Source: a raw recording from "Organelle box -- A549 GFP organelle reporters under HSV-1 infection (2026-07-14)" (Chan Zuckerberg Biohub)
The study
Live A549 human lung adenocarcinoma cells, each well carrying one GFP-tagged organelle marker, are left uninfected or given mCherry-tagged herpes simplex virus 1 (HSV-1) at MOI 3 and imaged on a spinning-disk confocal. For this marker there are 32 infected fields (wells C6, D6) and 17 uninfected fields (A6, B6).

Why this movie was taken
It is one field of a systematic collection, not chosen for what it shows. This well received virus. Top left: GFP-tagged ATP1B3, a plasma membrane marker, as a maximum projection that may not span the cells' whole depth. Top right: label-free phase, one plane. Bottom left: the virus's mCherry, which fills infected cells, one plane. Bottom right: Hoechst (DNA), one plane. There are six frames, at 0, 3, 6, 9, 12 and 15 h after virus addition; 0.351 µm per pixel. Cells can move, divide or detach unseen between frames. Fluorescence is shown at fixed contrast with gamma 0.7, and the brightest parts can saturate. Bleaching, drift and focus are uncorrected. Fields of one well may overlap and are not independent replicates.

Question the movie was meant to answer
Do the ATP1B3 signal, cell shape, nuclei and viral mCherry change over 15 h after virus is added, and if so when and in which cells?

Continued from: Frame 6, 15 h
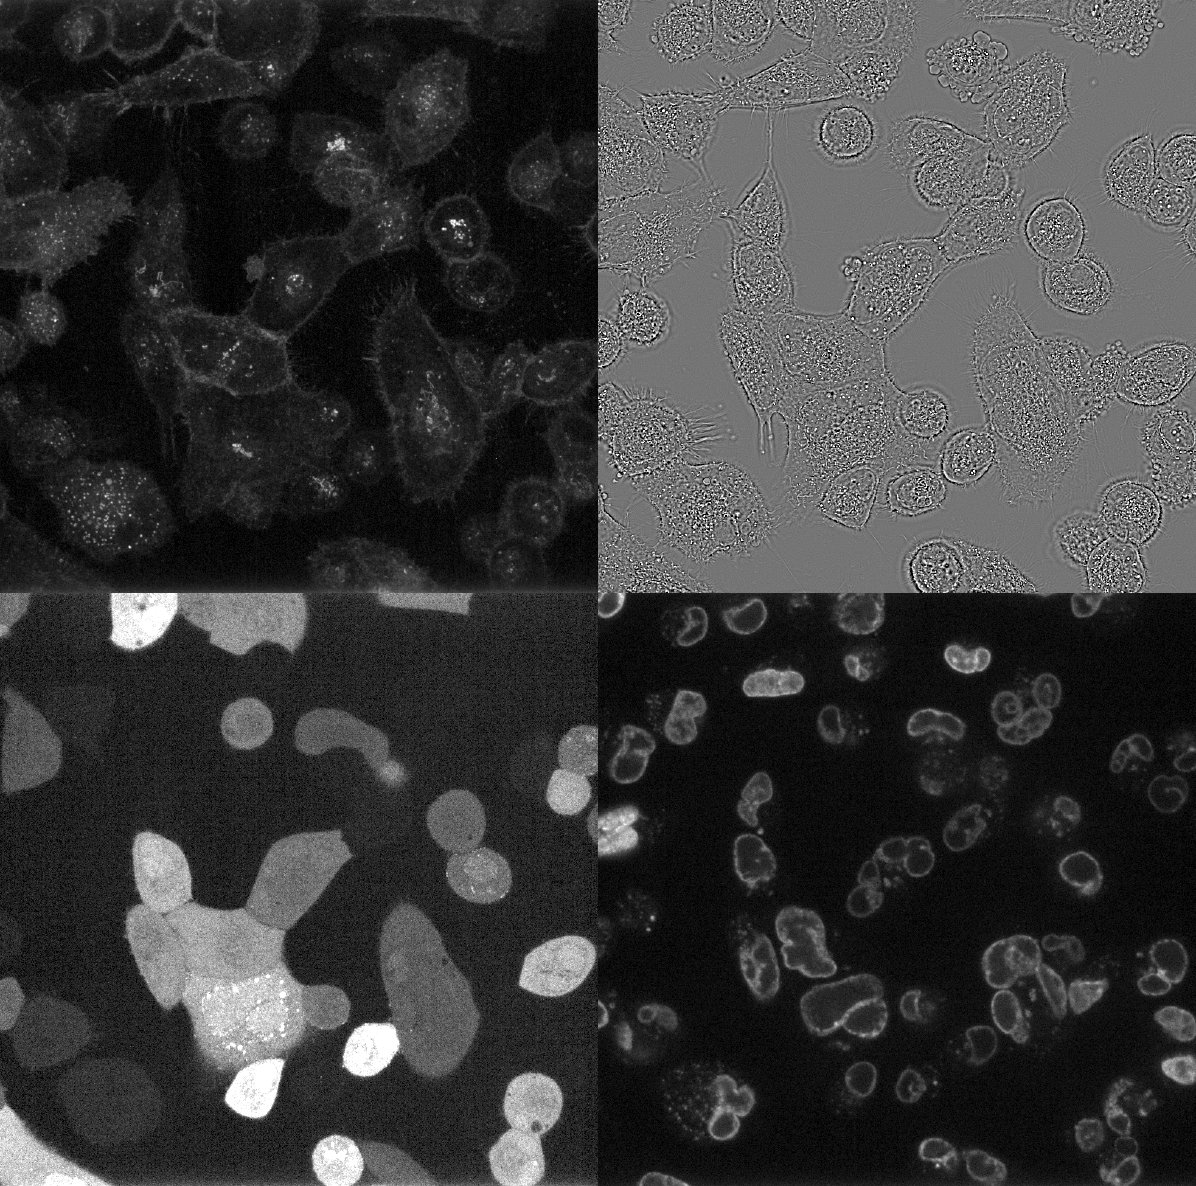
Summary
The A549 sheet first spread, then came apart as HSV-1 gene expression began cell by cell. ATP1B3, a Na⁺/K⁺-ATPase β subunit, marked contacts, free edges and puncta at 0 h. By 3 h cells had nearly closed the main gap, with no viral mCherry. By 6 h many had retracted and some nuclei showed rimmed chromatin, but only one cell clearly expressed mCherry and a second barely did. At 9 h several did, and the first positive cell's chromatin formed a rim around two Hoechst-poor chambers, probably enlarging viral replication compartments. By 12 h about half the nuclei lay in positive cells, at uneven levels, as expected if genome dose and start time differed between cells. By 15 h about three-quarters did, most nuclei were rimmed, and ATP1B3 puncta had gathered beside several nuclei. Margins and retraction fibres stayed labelled, but ATP1B3 over the cells fell to below a quarter of its 0 h level. HSV-1 thus appears to remodel the nucleus, and probably depletes or redistributes the tagged pump while part of it stays at the surface.

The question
Largely yes. All four features changed, and three uninfected fields from two wells, compared over 15 h, separate most of these changes from routine culture: they showed no mCherry, filled or kept filled their gaps, kept mostly evenly stained nuclei and continued to divide. mCherry appeared clearly in one cell at 6 h, several at 9 h, about half at 12 h and about three-quarters at 15 h. Retraction was plain by 6 h, largely in cells without detectable mCherry, and two more infected fields, one from a second well, retract as well. Rimmed chromatin rose from about a fifth of nuclei at 6 h to about four-fifths at 15 h, though focus adds to the early figure. ATP1B3 over the cells fell to about 58, 43, 30 and 23% of its 0 h level at 6, 9, 12 and 15 h, against 71–84% at 15 h in uninfected fields, so bleaching explains only a small part. Rounding beyond the projected depth remains possible. The loss was equal in mCherry-positive and negative cells, so it does not track the reporter. The comparison implicates the virus inoculum, but cannot say which viral step acts.

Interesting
1. Rounding preceded clear mCherry in several cells that later became positive (6–12 h), and uninfected sheets did not retract. Incoming or early viral proteins may weaken adhesion; HSV-1 lowers integrin-adhesion gene transcription within 8 h in fibroblasts [PMC7925104]. The order is well supported for those cells, the mechanism uncertain. Compare UV-inactivated-virus wells, with immediate-early protein staining.

2. The broad cell to the right of the first positive cell, whose outline encloses several nuclei, gathered its ATP1B3 puncta among them between 12 and 15 h while staying spread, so rounding alone cannot explain clustering there. Virus may redirect recycling or secretory membranes; I am moderately confident. Co-image Rab11 and Golgi markers, and measure surface ATP1B3 by antibody on unpermeabilised cells, if an extracellular epitope is available. A junction stain would tell fusion from overlap.

3. ATP1B3 dimmed about equally in cells with and without mCherry. Infection may run ahead of the reporter, or all cells may respond to the inoculum; host shutoff would lower new pump synthesis. The dimming is clear, its cause open. Measure total and surface ATP1B3 with full-depth stacks.

4. mCherry formed puncta in some cells by 9 h and larger bodies by 12 h, rather than only filling them. These could be viral assemblies, aggregates or lysosomes holding acid-resistant mCherry. The puncta are clear, their identity unknown. Stain for capsid and LAMP1, with correlative electron microscopy.

